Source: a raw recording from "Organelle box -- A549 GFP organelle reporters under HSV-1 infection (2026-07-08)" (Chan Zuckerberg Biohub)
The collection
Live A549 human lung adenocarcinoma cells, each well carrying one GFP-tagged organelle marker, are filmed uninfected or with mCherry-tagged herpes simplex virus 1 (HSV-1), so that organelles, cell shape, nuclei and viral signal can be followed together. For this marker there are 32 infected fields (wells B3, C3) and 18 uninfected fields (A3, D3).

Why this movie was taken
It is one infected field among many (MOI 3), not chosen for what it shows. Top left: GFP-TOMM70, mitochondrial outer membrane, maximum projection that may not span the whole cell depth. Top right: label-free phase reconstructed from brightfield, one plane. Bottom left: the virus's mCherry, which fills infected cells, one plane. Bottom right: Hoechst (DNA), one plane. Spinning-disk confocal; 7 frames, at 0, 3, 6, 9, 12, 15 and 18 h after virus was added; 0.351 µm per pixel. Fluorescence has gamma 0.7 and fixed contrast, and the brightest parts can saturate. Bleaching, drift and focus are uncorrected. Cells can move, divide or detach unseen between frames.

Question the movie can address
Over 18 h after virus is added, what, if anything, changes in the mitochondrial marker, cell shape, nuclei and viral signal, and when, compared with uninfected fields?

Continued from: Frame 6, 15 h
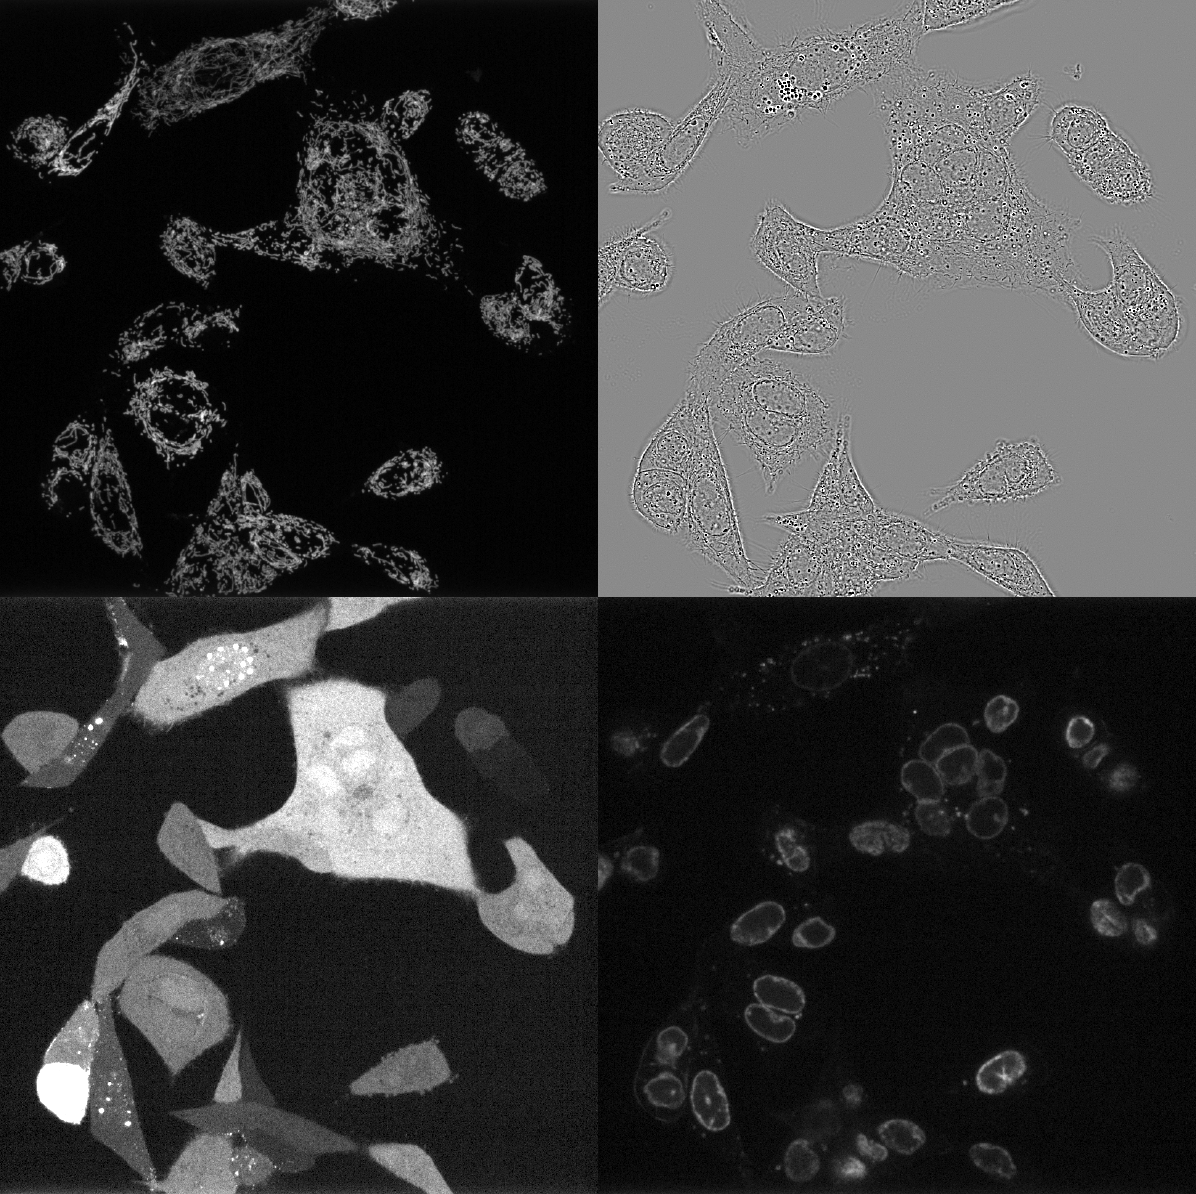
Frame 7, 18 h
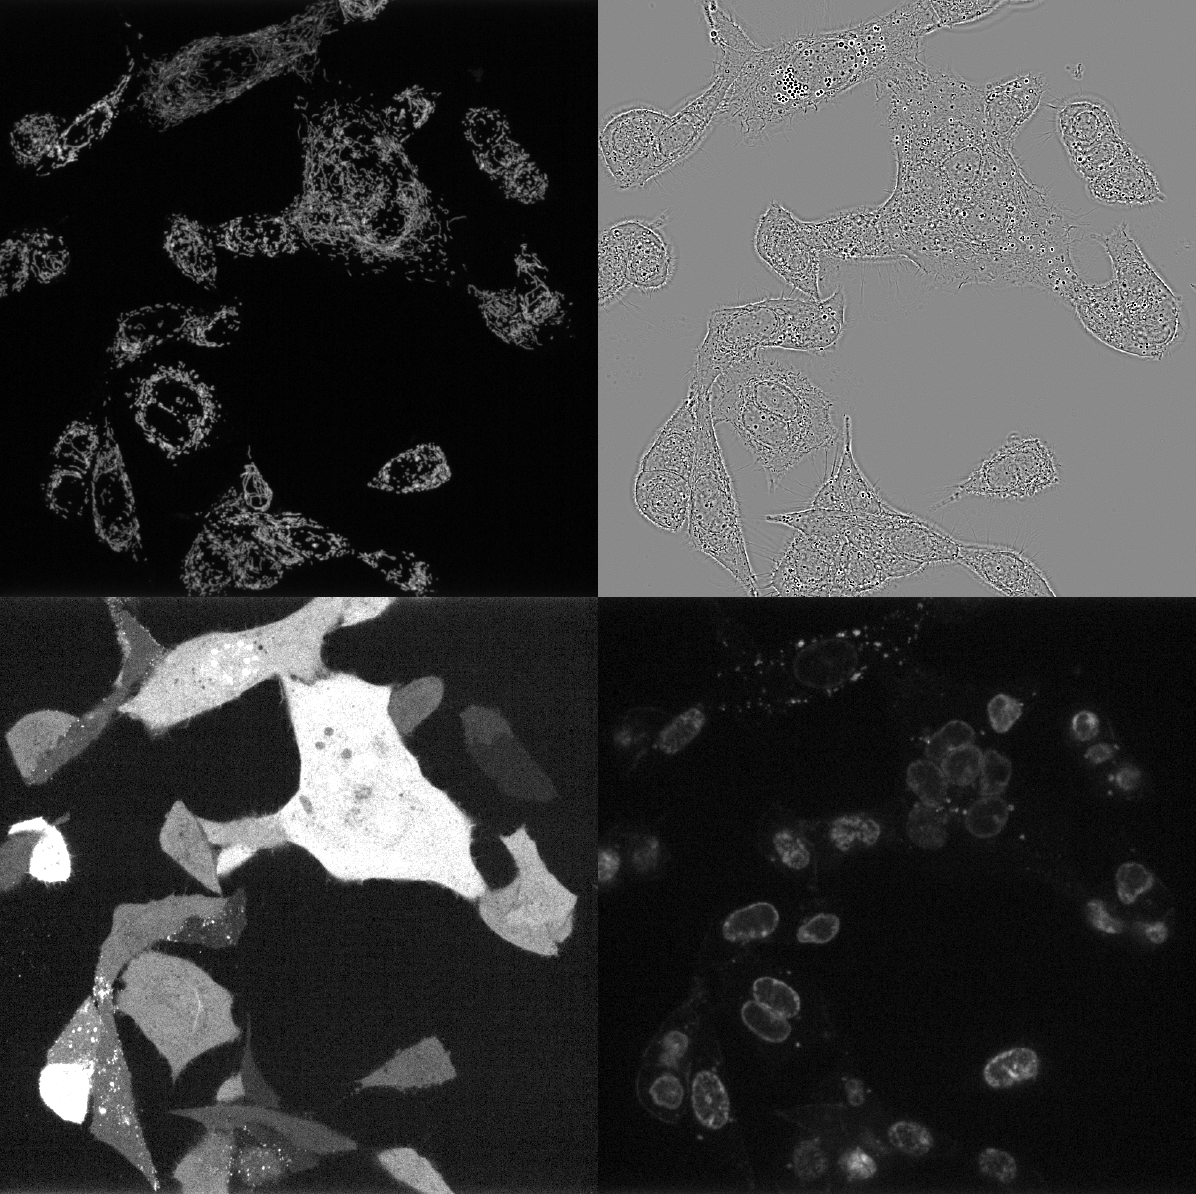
Infected cells are still making and retaining viral reporter without visible lysis: the central syncytium brightens to near saturation, while the small cell beside it and the lower part of the capsule gain mCherry more modestly and the capsule's upper cell does not. Fusion remains selective, because the left-arm cell keeps a sharp border and the upper cell keeps its own mCherry level where it meets the syncytium.

The six syncytial nuclei surround a few Hoechst-positive puncta, possibly lysosomes gathered at a shared microtubule centre, as mitochondria curve around the cluster. Several mCherry-excluding vacuoles stand out there. In the lower-left spindle cell, mCherry puncta have multiplied both inside the nucleus and in the cytoplasm toward its brighter neighbour; nuclear protein foci and cytoplasmic uptake or autophagy may therefore both occur, and neither is proved.

Nuclear mCherry excess has faded in the unsaturated two-nucleus compartment, from about 1.2 to 1.1 times the cytoplasm, weakening my stable-retention idea, although focus could contribute. Chromatin remains rimmed there. Its mitochondria are short, and those of the syncytium are mostly short rods with a few longer threads; the upper cell keeps threads, so fragmentation is not universal. Three uninfected fields show no comparable shortening. The very bright compact cell at the left has spread a thin crescent over its dimmer neighbour but its body stays compact, so strong expression does not abolish protrusion.

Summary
HSV-1 turns each nucleus into a site of viral transcription and DNA replication, while viral glycoproteins on infected cells can fuse neighbouring membranes. At 0–3 h these A549 cells lacked detectable mCherry, one cell was finishing division, and mitochondrial threads lengthened. By 6 h one adjoining pair expressed the reporter strongly, its chromatin was rimmed, and the island had loosened, with some cells rounding. By 9 h expression was widespread and about five central nuclei shared an even mCherry pool, which fits a syncytium. It absorbed a large neighbour by 12 h, and that cell's long mitochondria became short rods. Its six nuclei stayed clustered to 18 h as reporter accumulated and chromatin rims became more common. Threads persisted in the upper cell, and some rounded cells respread. Expression remained very uneven at 18 h, and no infected cell visibly lysed.

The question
Viral signal is clearest: absent at 0–3 h, patchy at 6 h, widespread at 9 h and near saturation in some cells by 15–18 h; three uninfected fields stay at background. Chromatin rims appear from 6 h and spread through 15 h; uninfected nuclei stay textured and mitotic figures continue. Cells cover 55% of this field at 0 h and 47% at 18 h, and two other infected fields also shrink, while uninfected cells grow from about 70% to about 95%. Mitochondria change in two phases. Free ends per unit length fall at 3–6 h, then rise by 18 h in all three infected fields, with little change in uninfected ones. Other work reports both elongation (PMC9262197) and fragmentation (PMC8609356). TOMM70 signal falls to 58–64%, against 68–77% uninfected, so bleaching probably explains much of it. Hoechst falls faster with infection by 6 h, through an unproven mixture of dye loss, chromatin change and focus. Two wells per condition limit the comparison.

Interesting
1. Fusion is selective. The first-positive pair keeps a bright/dim border from 6 to 18 h, and the syncytium's left neighbour, brighter at 9 h and dimmer by 15 h, probably never joins, while the central cells merge. Neighbours may differ in surface glycoproteins, receptors or junctions. I am confident of the borders and fairly confident of fusion. A membrane dye, photobleaching across borders and glycoprotein B or D blockade would test this.

2. Syncytial nuclei cluster from 9–12 h and surround Hoechst-positive puncta at 15–18 h. Merged centrosomes and dynein may draw nuclei and lysosomes together, perhaps rearranging mitochondria too. The clustering is clear, the mechanism a guess. Centrosome and lysosome labels, with nocodazole or dynein inhibition, would test it.

3. The upper cell's bright mCherry foci lie inside its nucleus from 9 h, not in its cytoplasmic vesicles, and a few other cells develop nuclear foci later. Some fluorescent capsid-protein fusions form nuclear aggregates (PMC3432071), but this virus's tag is not specified, so viral assemblies and reporter clumping both remain possible. I am confident of the location, unsure of the content. Staining for capsid and replication-compartment proteins would separate these.

